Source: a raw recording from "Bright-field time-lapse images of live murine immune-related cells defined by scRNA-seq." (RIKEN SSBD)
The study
The depositors filmed single live mouse cells in bright field (Nikon Ti2-E, 20x objective), then isolated each with an automated cell picker and profiled it by single-cell RNA sequencing, which gave its type. One set covers three cell lines (T cell, leukemia, hematopoietic progenitor); the other covers primary CD4+ T, CD8+ T and B cells from blood.

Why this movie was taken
It is one of many recordings pairing label-free images of a cell with its sequencing-defined type, and was not chosen for any event. It shows one cell typed as the T cell line; the three lines were imaged as a mixture (inferred from the file name). There is no fluorescent marker: grey levels are optical contrast in one focal plane and depend on focus. 30 frames, 1 min apart, 0 to 29 min. The field is 32 x 32 µm, 100 x 100 px enlarged 4x (0.08 µm per pixel as shown), so fine detail is interpolated. Contrast is fixed; no frames were dropped or averaged. The crop appears re-centred on the cell (inferred), so travel cannot be read. No treatment is recorded; medium, temperature and substrate are unknown.

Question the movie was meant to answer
What do the outline, size and internal texture of this live cell look like, and do they change over 29 min?

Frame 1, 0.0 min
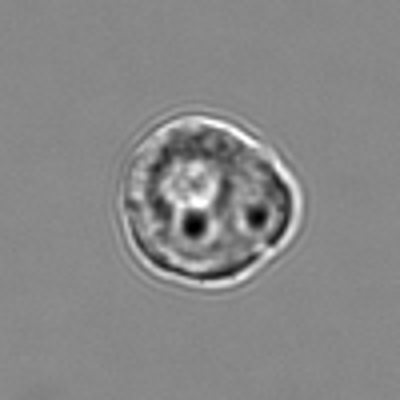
This is a single living mouse T-line cell, about 14 µm across, larger than a resting blood lymphocyte (typically 6-8 µm in other work) and in keeping with the growing state of a cultured line. In such cells a large nucleus fills much of the volume, leaving a thin layer of cytoplasm with mitochondria, vesicles and lipid droplets. Beneath the membrane, an actin-myosin cortex holds the cell round; local weakening of that cortex lets out blebs, while local actin assembly pushes out broader protrusions. The recording asks how stable this outline and interior are over 29 minutes without any known stimulus, before the cell's transcripts are read.

The cell now looks intact, with a continuous, sharp boundary and no debris or detached fragments. It is slightly polarized: one side bulges into a broad lobe, set off by a shallow notch, which could be a protrusion, a bleb or a fixed asymmetry. Two compact bodies of roughly 2 µm, each with a bright surround, are probably lipid droplets or vacuoles; their dark centres depend on focus, so they cannot be identified by contrast alone. The bright, grainy patch beside one of them may be nuclear material or clustered vesicles. No condensed chromosomes or cleavage furrow is evident, so division is not apparent.

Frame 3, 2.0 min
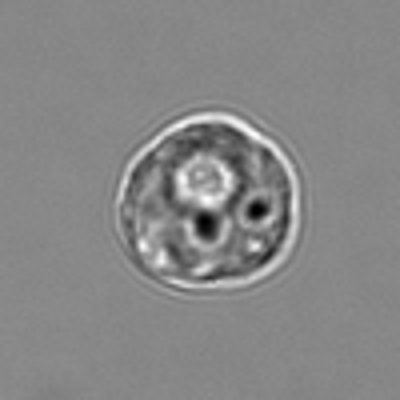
The cell's cortex is actively remodelling: the lobe seen at the start was a temporary protrusion, not a fixed asymmetry. By 1 min it had narrowed to a small knob beside the outer dark body, and by 2 min the cell had drawn it in and become rounder on that side, while a broad, low dome with shallow shoulders had formed at the top. Retraction within a minute or two fits a bleb, in which new actin and myosin assemble under the membrane and pull it back. A small actin-driven protrusion, or the cell rolling, could look similar. Overall size hardly changes, so this is probably cytoplasm being redistributed rather than swelling.

Inside, the grainy patch now shows a clear rim about 5 µm across, making a single rounded body (perhaps a large vacuole, or part of the nucleus) likelier than loose vesicles. The two dark bodies persist and lie about 1 µm closer together, through cytoplasmic flow or rotation. Bright granules newly visible near the edge may only have come into focus.

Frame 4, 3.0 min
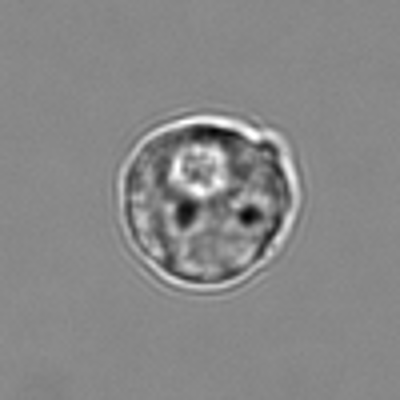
The cortex goes on remodelling, and its active site has shifted. The low dome has been largely drawn back in, while a small knob about 2 µm wide, set off by a sharp cleft, has appeared at one of the dome's shoulders, where the edge was only slightly indented a minute ago. A sharp-necked bulge arising within a minute fits a new bleb, with cytoplasmic pressure pushing membrane out where the cortex is weak or detached; a small actin-driven ruffle, or a fold made as the dome contracted, could look the same. The cell's overall width hardly changes, so there is no sign of general swelling.

Inside, the ringed body keeps its size and grainy centre, supporting one coherent structure, but its outline is more angular. The two dark bodies have moved about 0.7 µm apart, from 4.3 to 5.0 µm, undoing most of their earlier approach, so they are probably not joined. The bright peripheral granules have faded and the dark bodies' surrounds have weakened, consistent with tilting or a focus change.

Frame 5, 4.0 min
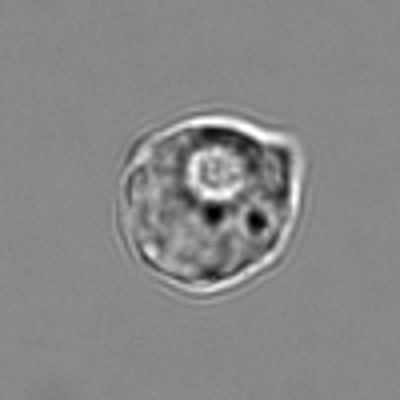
The cell has enlarged its newest protrusion instead of drawing it back: the narrow knob has become a broad, angular corner about 4-5 µm across its base, and the sharp cleft beside it has opened into a shallow shoulder. The bleb reading is now weaker, because a bleb usually stays rounded, whereas a pointed corner with straightened sides fits actin-driven extension or a cortex stretched under tension. A bleb that broadened as its neck gave way remains possible. On the opposite flank a second, faint contour now lies along the edge, perhaps a thin fold or bulge.

The contents have shifted toward the protruding side: the inner dark body by about 2 µm, the ringed body by more than 1 µm, and the outer dark body by only about 0.5 µm, bringing the two dark bodies closer again. Cytoplasmic flow could do this, but rolling would also move structures near the edge least. The ringed body is rounder again, so its angularity was not lasting. Overall width is almost unchanged.

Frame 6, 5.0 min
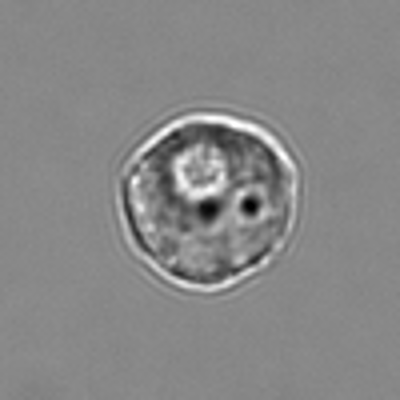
The cell has largely withdrawn its angular protrusion within a minute, leaving only a blunt angle lower on that flank, so this too was a short-lived cortical event. The earlier size and shape comparison cannot settle its type: both a collapsing actin-rich ruffle and a bleb recaptured by actomyosin could retract this fast. The faint contour on the opposite flank has gone, fitting a transient fold or bulge that flattened. Overall width stays near 14 µm, again favouring local remodelling over a volume change.

The ringed body and the two dark bodies have turned as one unit: all three lines joining them swing by about 16° in the same sense, while their lengths change by less than 0.2 µm. Against the faint background texture the ringed body itself stays in place, so the dark bodies pivoted about it. A rigid turn like this fits rotation of the interior, or of the whole cell, better than loose streaming over this minute; the residual angle did not turn with them, so rotation alone cannot explain the outline change. The ring is less complete on its outer side, and granules reappear along the flank where the fold lay, probably through tilt or focus.

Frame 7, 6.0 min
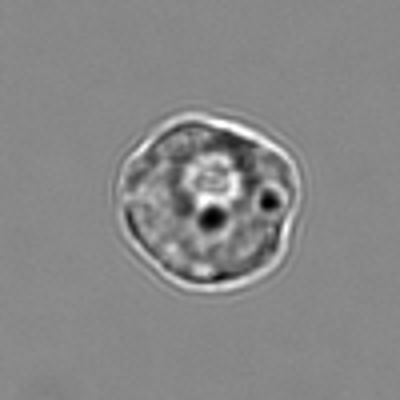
The cell has reshaped its cortex again, drawing in a shallow dent on the lower flank near the outer dark body and bulging into a broad lobe just beside it. Locally stronger actomyosin contraction could pull the dent inward and push cytoplasm into the lobe, although a weakened or actin-extended cortex could make the lobe instead. The opposite upper shoulder has become flatter, and overall width stays near 14 µm, again favouring redistribution over swelling.

The outer dark body has moved about 1.5 µm into the lobe, widening its gap from the inner one from about 3.3 to 4.7 µm. The ringed body and inner dark body have shifted together by about 1 µm, toward the cell's middle and lower part, keeping their spacing; they may be linked or simply carried by the same flow. These unlike paths mean the in-plane turning suggested last minute did not continue, but rolling out of the plane remains possible. The sharper inner body, more complete ring and lost flank granules probably reflect tilt or focus.

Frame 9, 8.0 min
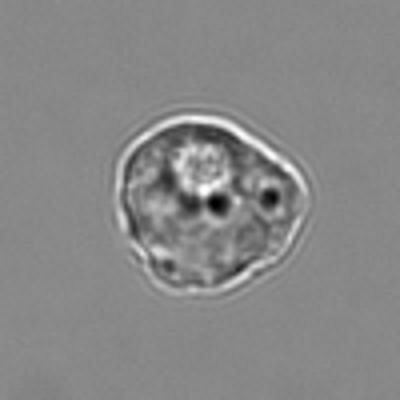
The cell is pushing out its side near the outer dark body and stretching slightly along that axis, from about 14 to 15 µm, while staying about 14 µm across. By 7 min the dent there had filled into a broad lobe, and the opposite flank had come to a point. By 8 min that point was gone and the lobe had tapered into a blunt corner. The taper fits actin-driven extension or a cortex under tension better than a free, rounded bleb. A small cleft and bulge, with a faint second contour, have also formed on the lower flank away from the corner, perhaps a new bleb or fold. The slight elongation could be a shape change at constant volume, since thickness is unseen.

Inside, the ringed body and inner dark body have kept about 3.2 µm between them through another shift of over 1 µm, strengthening the idea that they are linked. The outer dark body did not follow the advancing edge, so cytoplasm probably filled the space beyond it. A fainter dark spot beside the inner body has sharpened, possibly through focus.

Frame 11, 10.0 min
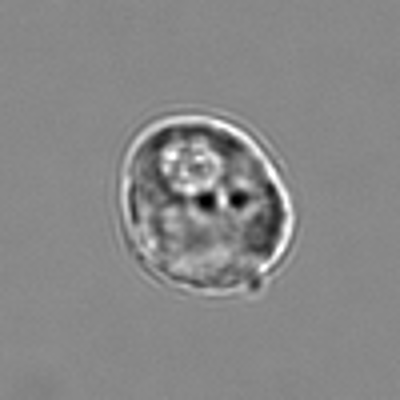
The cell has pulled in its blunt corner, shortening from about 15 to 14 µm. The corner first broadened into a flat-ended lobe with a small ledge by 9 min, then rounded off by 10 min, so the retraction was mostly in the second minute; actomyosin tension drawing in an actin-rich protrusion probably explains it. The lower-flank cleft and bulge had already smoothed out by 9 min, fitting another transient fold or bleb. By 10 min a new 1-2 µm knob stands beside the retracted lobe, where the edge had been shallowly indented. It could be a small bleb, a membrane fold gathered during retraction, or a particle on the surface.

The outer dark body closed on the inner one early, from about 4.2 to 2.6 µm by 9 min, before most of the retraction, so the collapsing edge did not simply push it there. The faint third spot darkened at 9 min and faded again, probably through focus. The ringed and inner bodies separated to nearly 3.8 µm, then returned to about 3.1 µm, which argues against a rigid link.

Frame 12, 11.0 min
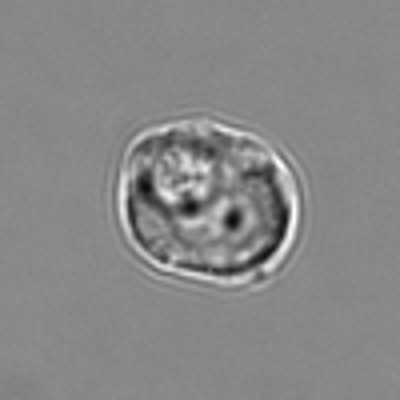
The cell is redistributing its cortex and contents: it has shortened by about 1 µm along one axis and widened by roughly 0.5 µm across it, so swelling is again not indicated. Its straight upper flank on the outer dark body's side now bulges, with a thin pale crescent between the membrane and a dark inner arc. This fits a shallow bleb, with membrane lifting ahead of the cytoplasm, but a tilted edge or thin ruffle could look similar. Against the faint background texture, the cell's middle has also shifted nearly 2 µm toward that side within the minute, its largest step so far. The top has become a low, blurred peak between flatter shoulders. The small knob projects less, but its dark core of under 1 µm still lies at the outer edge and moved along with the cell, so an attached particle or persistent membrane knob is as likely as a bleb being absorbed.

The dark bodies have parted from about 2.6 to 3.6 µm, while the inner one has come closer to the ringed body (about 3.1 to 2.5 µm), weakening any fixed link further. The ring's rim is less distinct, and a third dark spot has appeared on its far side. Rolling or focal change could explain both, so neither shows new organelle formation.

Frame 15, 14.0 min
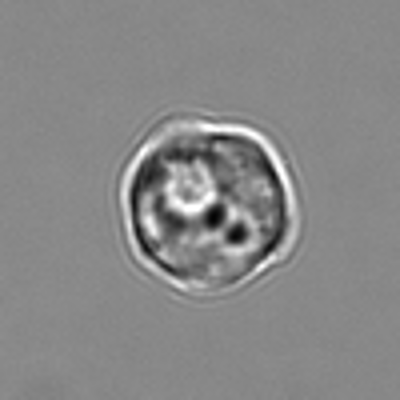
The cell has pushed out and reabsorbed another lobe. By 12 min it had stretched diagonally to roughly 16 by 13 µm, with a broad, rounded lobe at its lower end and a shallow indentation beside it. The pale space between the lobe's edge and a dark inner arc fits a bleb lifting off the cortex, although an actin-driven bulge could look similar. The dark-cored knob sat where the lobe met the lower flank, so it outlasted its first minute and is no ordinary short-lived bleb. The lobe shrank to a blunt corner by 13 min, and the cell was nearly round, about 14 µm across, by 14 min, probably through renewed actomyosin tension. During this rounding, by 13 min, the cell's middle moved back by nearly 2 µm against the background, cancelling its earlier step. A pale step remains on the lower flank, perhaps the knob out of focus, and a shallow pale bulge has formed at the top.

The two dark bodies parted to about 4.2 µm, then closed to 2.2 µm as the lobe withdrew. The third spot sharpened at 12 min and blurred afterwards; it and the inner body shifted around the ringed body in the same sense. The dark bodies' own axis then turned the opposite way, so flow or out-of-plane rolling fits better than rigid in-plane rotation.

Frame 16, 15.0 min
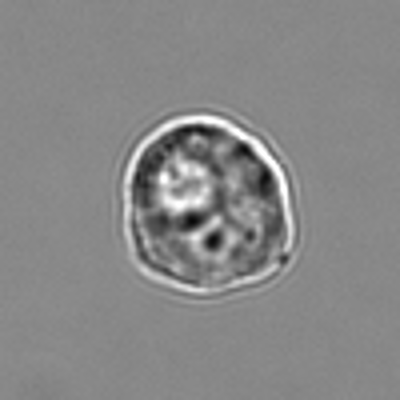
The cell is now filling its shallow top bulge rather than drawing it back: the membrane there stays about where it was, while the dark, granular interior has advanced against a newly sharp rim, making one smooth dome. Cytoplasm entering a bleb as its cortex rebuilds could do this, though the edge coming into focus would look similar. The upper shoulder beside the dome has flattened, probably as cortical tension shifted. The pale step on the lower flank has become a blunt corner with a dark spot of under 1 µm at the edge. Its size and place a little farther along the boundary suggest the same dark-cored knob seen at 10 to 12 min, so it is probably a lasting surface knob or attached particle. Overall width stays near 14 µm.

The two dark bodies have shifted together by nearly 2 µm, passing below the ringed body while holding their spacing near 2.3 µm. The ringed body moved only about 0.6 µm, so streaming or out-of-plane rolling fits better than uniform in-plane rotation. The inner body's elongation, the patchier ring and a new small dark spot may reflect tilt or focus.

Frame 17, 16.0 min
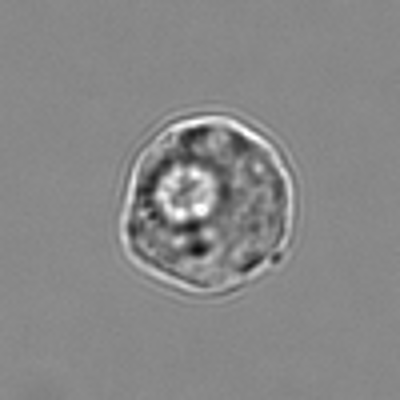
The cell is drawing its dome into a more angular outline, with straighter flanks meeting at blunt corners and overall width still near 14 µm. This fits uneven cortical tension, with actomyosin pulling some stretches of membrane tight. On the dome's ringed-body side, the dark interior has retreated about 1 µm from a membrane that barely moved, leaving a pale gap. The membrane may be separating from the cortex again, but the whole rim also dimmed and thinned, so last minute's dome filling may partly have been a focus change. The opposite lower corner has pulled in by about 0.7 µm; its dark spot travelled with it and now sits on the outer side of the edge, favouring an attached particle or tiny membrane knob over an inward fold.

The outer dark body moved about 1.3 µm beneath the inner one, which moved only about 0.5 µm, so their joint shift has not continued. The ringed body again has a complete rim, now beaded, perhaps vesicles or droplets clustered around a centre.

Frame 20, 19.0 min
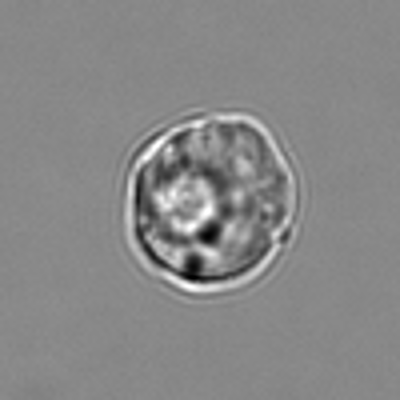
The cell has released its angular tension, then reshaped again at one flank. Its straight sides relaxed into a nearly round outline by 17 min, while a shallow, pale bulge with a faint rim formed beside the edge spot. By 18 min the rim there was firmer and the spot lay elongated between an inner line and the outer contour; by 19 min that stretch had pulled in, leaving the spot in a small cleft. This fits a bleb whose cortex rebuilt and contracted. The apparent enclosure now favours a membrane fold or knob over an attached particle, though focus could mimic it. The upper flanks are flattened again, and width stays near 13.5-14 µm, without swelling.

The dark bodies parted from about 1.6 to 2.8 µm, mostly between 17 and 18 min. They and the ringed body then moved together by about 1 µm toward a lower edge that barely shifted, bringing the outer one against the cortex. Internal flow or rolling could carry them; the stronger dark band beneath that edge may be tilt or focus.

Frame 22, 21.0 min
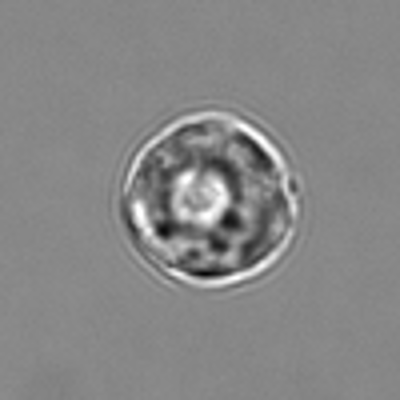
The cell first bulges unevenly, then rounds up as its contents turn. By 20 min it had stretched to roughly 14.5 by 13 µm, with a dome at the top and a shallow fold or bleb on the ringed-body flank. By 21 min these had smoothed and it was again about 13.5-14 µm across, fitting renewed cortical tension without volume change.

The dark bodies barely moved in the first minute; in the second, if their identities held, both shifted about 2 µm in one turning sense. The bright streak on the opposite flank moved similarly, while the more central ringed body moved only about 0.5 µm. This suggests partial whole-cell rotation or circulating cytoplasm. The edge spot, indistinct at 20 min, is now about 4 µm farther along the boundary in the same sense, supporting rotation if it is the same spot. It sits outside the main contour again, weakening last note's enclosed-fold reading. Extra dark spots and a less even ring may mean rolling or refocusing, so body identities are less certain.

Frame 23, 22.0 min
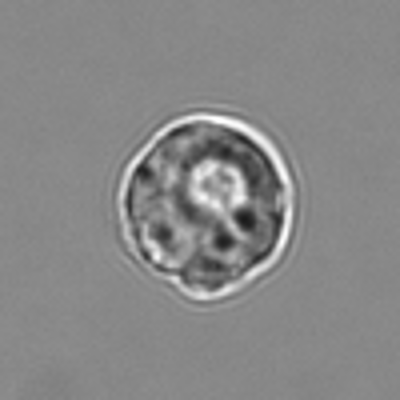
The cell has pushed out a new lobe about 6 µm wide at its lower end, with a sharp notch on one side and a shallow shoulder on the other. It has lengthened by roughly 0.7 µm along that axis while keeping its width near 13.7 µm. The dark band that lay against this edge stays nearly in place as the membrane moves about 1 µm beyond it, and grainy cytoplasm fills the gap. This fits a bleb leaving its old cortex behind, though an actin-driven bulge is possible.

The ringed body has shifted about 1.6 µm, sideways more than away from the lobe, so it was not carried into it. The neighbouring dark bodies moved only about 1.3 and 0.5 µm, and the dark spot beyond them barely moved, which favours uneven flow or out-of-plane rolling over rigid rotation. The ring now extends a pale strand between the two bodies, perhaps a membrane fold or aligned vesicles. The edge spot is no longer distinct. The thicker rim and sharper bodies suggest some refocusing.

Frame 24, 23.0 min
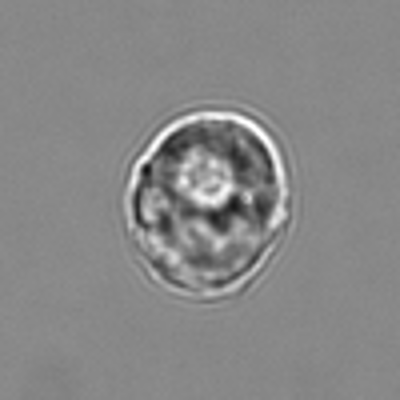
The cell has turned its narrow lower lobe into a much broader dome: the notch has filled, the bulge now spans roughly 10 µm, and its tip barely advances. Spreading of the bulge sideways fits cortex giving way beside a bleb's neck, though an actin-driven bulge is possible. A fresh dark line just inside part of the thin rim could be cortex rebuilding there, or a focus effect. The cell has narrowed from about 13.7 to 12.7 µm at unchanged length, probably by contracting around the middle and redistributing contents, perhaps into unseen thickness.

A small cleft with a bright spot marks where the dome meets one flank, perhaps folded membrane; nothing suggests a division furrow.

The dark bodies lie roughly 1-2 µm farther from the dome than before, leaving pale, grainy cytoplasm there. The ringed body has shifted about 1.1 µm, but mostly sideways and only about 0.6 µm away from the dome. The edge-side dark spot barely moved, again favouring uneven flow or rolling. The dark bodies now blur together, probably by overlap or refocusing, and the strand has gone, so it was no lasting link.

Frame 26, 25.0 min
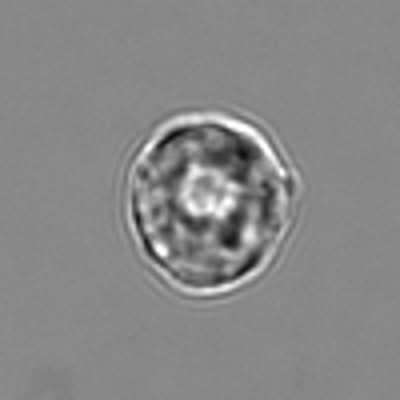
The cell is consolidating its broad dome as its contents move back into it. By 24 min the membrane fold at the dome's edge had smoothed into shallow shoulders on both sides, and a dark band lined most of the dome's rim. That would fit a bleb rebuilding its cortex, though the rim also brightened and thickened all around, so focus contributes. The dome has been reshaped rather than withdrawn: the cell still measures about 14.5 by 13 µm.

The ringed body moved about 1 µm toward the dome, in two similar steps over the two minutes, and a dark body sharpened about 2 µm farther that way, undoing the earlier retreat from the dome. A second, fainter dark patch lies beneath the ringed body, about 3-4 µm from it, but since the two had blurred together, their identities are uncertain.

By 25 min a new knob of roughly 1 µm had appeared beside a freshly straightened upper flank, on a stretch smooth a minute earlier. It stands where the edge spot lay at 21 min, so that surface knob or attached particle may have rolled or focused back into view; a new small bleb or a fold gathered by local tension is also possible.

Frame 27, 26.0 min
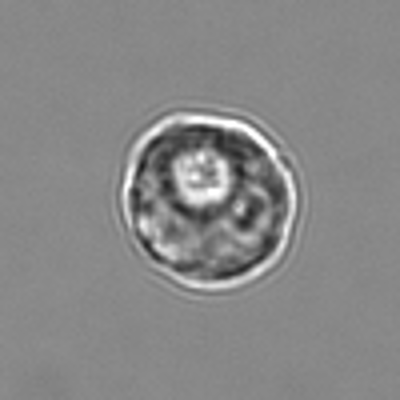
The cell is rounding up again: it has shortened from about 14.6 to 14 µm and widened from about 13 to 13.8 µm. This fits cortical tension evening out and contents spreading sideways, without evidence of swelling. The small knob has nearly merged into the outline as the flank below it filled out, leaving only a shallow step almost 2 µm farther up the edge. It may be a bleb or fold being absorbed, or a knob or particle rolling out of focus; the one-minute interval cannot separate these.

The ringed body has moved a little over 1 µm away from the lower dome, and the nearby dark body about 1.9 µm in a diverging direction, upward and outward. The knob's remnant shifted up the edge as well, but the streak on the opposite flank did not clearly follow, so partial rolling or uneven flow fits better than rigid in-plane rotation. The ring is now fuller and encloses distinct granules, favouring clustered vesicles or droplets, while a pale arc surrounds the dark body. The thicker rim means refocusing may have sharpened both. The second dark patch can no longer be traced separately.

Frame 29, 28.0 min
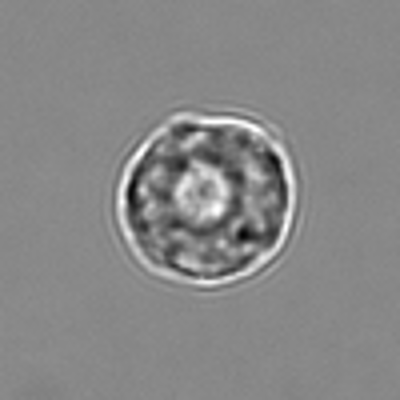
The cell keeps turning its cortex over while its contents return to the middle. By 27 min the lower flank on the side away from the dark body had flattened, with the rim split into faint double lines, and by 28 min that stretch had filled out smoothly. This fits a shallow fold or bleb being reabsorbed. The knob's last step is no longer distinct, while a new low, blunt corner has risen at the top beside a straight flank. A small bleb or uneven cortical tension could make it. The cell stays about 14 µm across, without evidence of swelling.

The ringed body has moved about 1.3 µm and the dark body about 1 µm back toward the lower edge, staying about 4.8-4.9 µm apart throughout. Shared flow or rolling would explain this; their earlier changes in spacing argue against a tether. The ring was most complete at 27 min, then became dimmer and irregular as the rim thinned, so refocusing or tilt is likelier than organelle breakdown.

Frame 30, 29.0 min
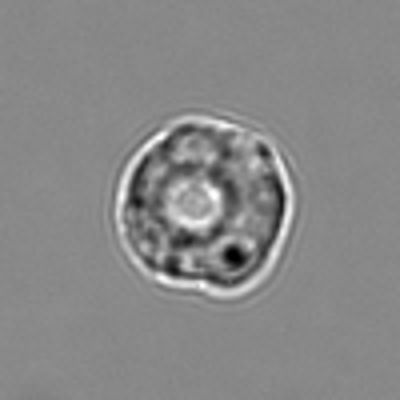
The cell ends the recording still remodelling its cortex, with a new lobe about 5-6 µm wide beside the dark body and a small notch where it meets the flatter lower flank. Against the background, the edge there has advanced by about 0.7 µm, while the dark body moved about 1.2 µm in roughly the same direction, so cytoplasm probably flowed into a yielding stretch of cortex, as in a bleb; an actin-driven bulge or rolling remains possible. A dark band already lines the lobe, perhaps cortex. The top corner has relaxed into a low dome beside a flattened shoulder.

The ringed body followed by only about 0.4 µm, widening its gap from the dark body from about 4.8 to 5.3 µm, further evidence against a tether. Its complete rim has returned, supporting tilt or focus behind its earlier irregularity; the dark body's stronger contrast may share that cause.

Over 29 min, this T-line cell stayed intact and near 14 µm across, with short-lived protrusions and mobile contents, but no sustained swelling, lasting polarity or division. It also stayed in place: measured against the faint background texture, it wandered by at most about 2 µm and ended less than 1 µm from where it began.

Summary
This T-line cell behaved like a rounded, weakly attached or settled lymphoid cell (attachment was not recorded) whose cortex keeps yielding and recovering. Actin and myosin under the membrane probably hold it near-spherical; where this layer weakens, pressure can push out a bleb, while local actin assembly can make broader or pointed protrusions. A lobe present at 0 min was gone by 2 min. Others followed: an angular corner at 4 min, a blunt corner at 8 min, a diagonal lobe at 12 min, and a lower lobe at 22 min that spread into a dome by 23 min and was evened out by 26 min. Another lobe stood beside the dark body at 29 min. Most were reabsorbed within one to three minutes, and the active site kept moving. Inside, a ringed body of about 4.5-5 µm stayed recognizable while compact dark bodies shifted by up to 2 µm or more per minute, through flow, rolling or both; only between 4 and 5 min did the three turn together as a rigid unit, by about 16°. The cell neither divided nor broke apart, and it did not migrate.

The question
The movie answers this partly. The outline is clear: a continuous, nearly round boundary with shallow lobes, corners and notches that change from minute to minute (compare 0, 6, 15, 22 and 29 min). Size is fairly clear in projection: about 14 µm across, with projected area between about 140 and 170 µm², brief elongation to about 16 by 13 µm at 12 min and no sustained trend. Thickness is unseen, so constant volume is likely but unproven. Texture is grainy, with the ringed body, dark bodies and scattered granules, and it is rearranged throughout. How much of that is real remains unclear, because one focal plane and a possibly rolling cell also change contrast, and structures cannot be identified. Travel can be read from faint background texture that shifts as the crop follows the cell, provided the stage did not drift: the cell strayed at most about 2 µm, including a step out by 11 min and back by 13 min, and ended less than 1 µm from its start. The crops of two other T-line cells, followed the same way, strayed by about 3 and 9 µm.

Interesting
1. The ringed body keeps its size to within about 0.3 µm while much else is rearranged, although it wanders from about 3.5 µm off the cell's middle at 10 min to within 1 µm at 28-29 min. It could be part of the nucleus, a large vacuole or vesicles clustered around a centre. Immune cells including T cells can make large macropinocytic vacuoles, but these normally break up into tubules and smaller vesicles as they mature [PMC9630563], so its constancy argues against a young one. Three other T-line cells and one progenitor showed no body of equal contrast, though one T-line cell had a fainter one of similar size; it may therefore be particular to this cell or its focus. Its persistence is well supported, its identity is not. DNA, lysosome and centrosome dyes with z-stacks would separate these.

2. The protrusions wander without building a lasting front, which could mean an unstable cortex without sustained polarity signalling. I am confident about the turnover, unsure whether these are blebs or actin-driven. Blebs are described as growing in about 10-30 s and retracting over 1-2 min [PMC4632591], which matches the retractions here, but growth would fall between frames. In primary T cells, lowering Arp2/3 replaces lamellipodia with blebs [PMC7028084], so Arp2/3 inhibition should remove actin-driven corners and spare or increase blebs. Imaging LifeAct and a membrane marker every few seconds, with that and a myosin inhibitor, would test this; adding chemokine or confinement would show whether the cell can polarize.

3. A dark-cored knob of 1-2 µm rides on the surface from 10 to 12 min. A similar spot lies at the edge at 15-16, 18-19 and 21 min, and a knob at 25-26 min. If all are one structure, it moved about 80° around the boundary in one sense, while between 10 and 17 min the outer dark body went about 110° the other way. Surface and contents would then be moving separately. The gaps leave its identity open; a surface label and z-stacks would follow it.

4. Two prominent dark bodies become one traceable body by the end. Fusion, loss or simply moving out of focus are possible; the last is likeliest, since they blurred together at 23 min. Neutral-lipid and lysosome dyes with volumetric tracking would decide.

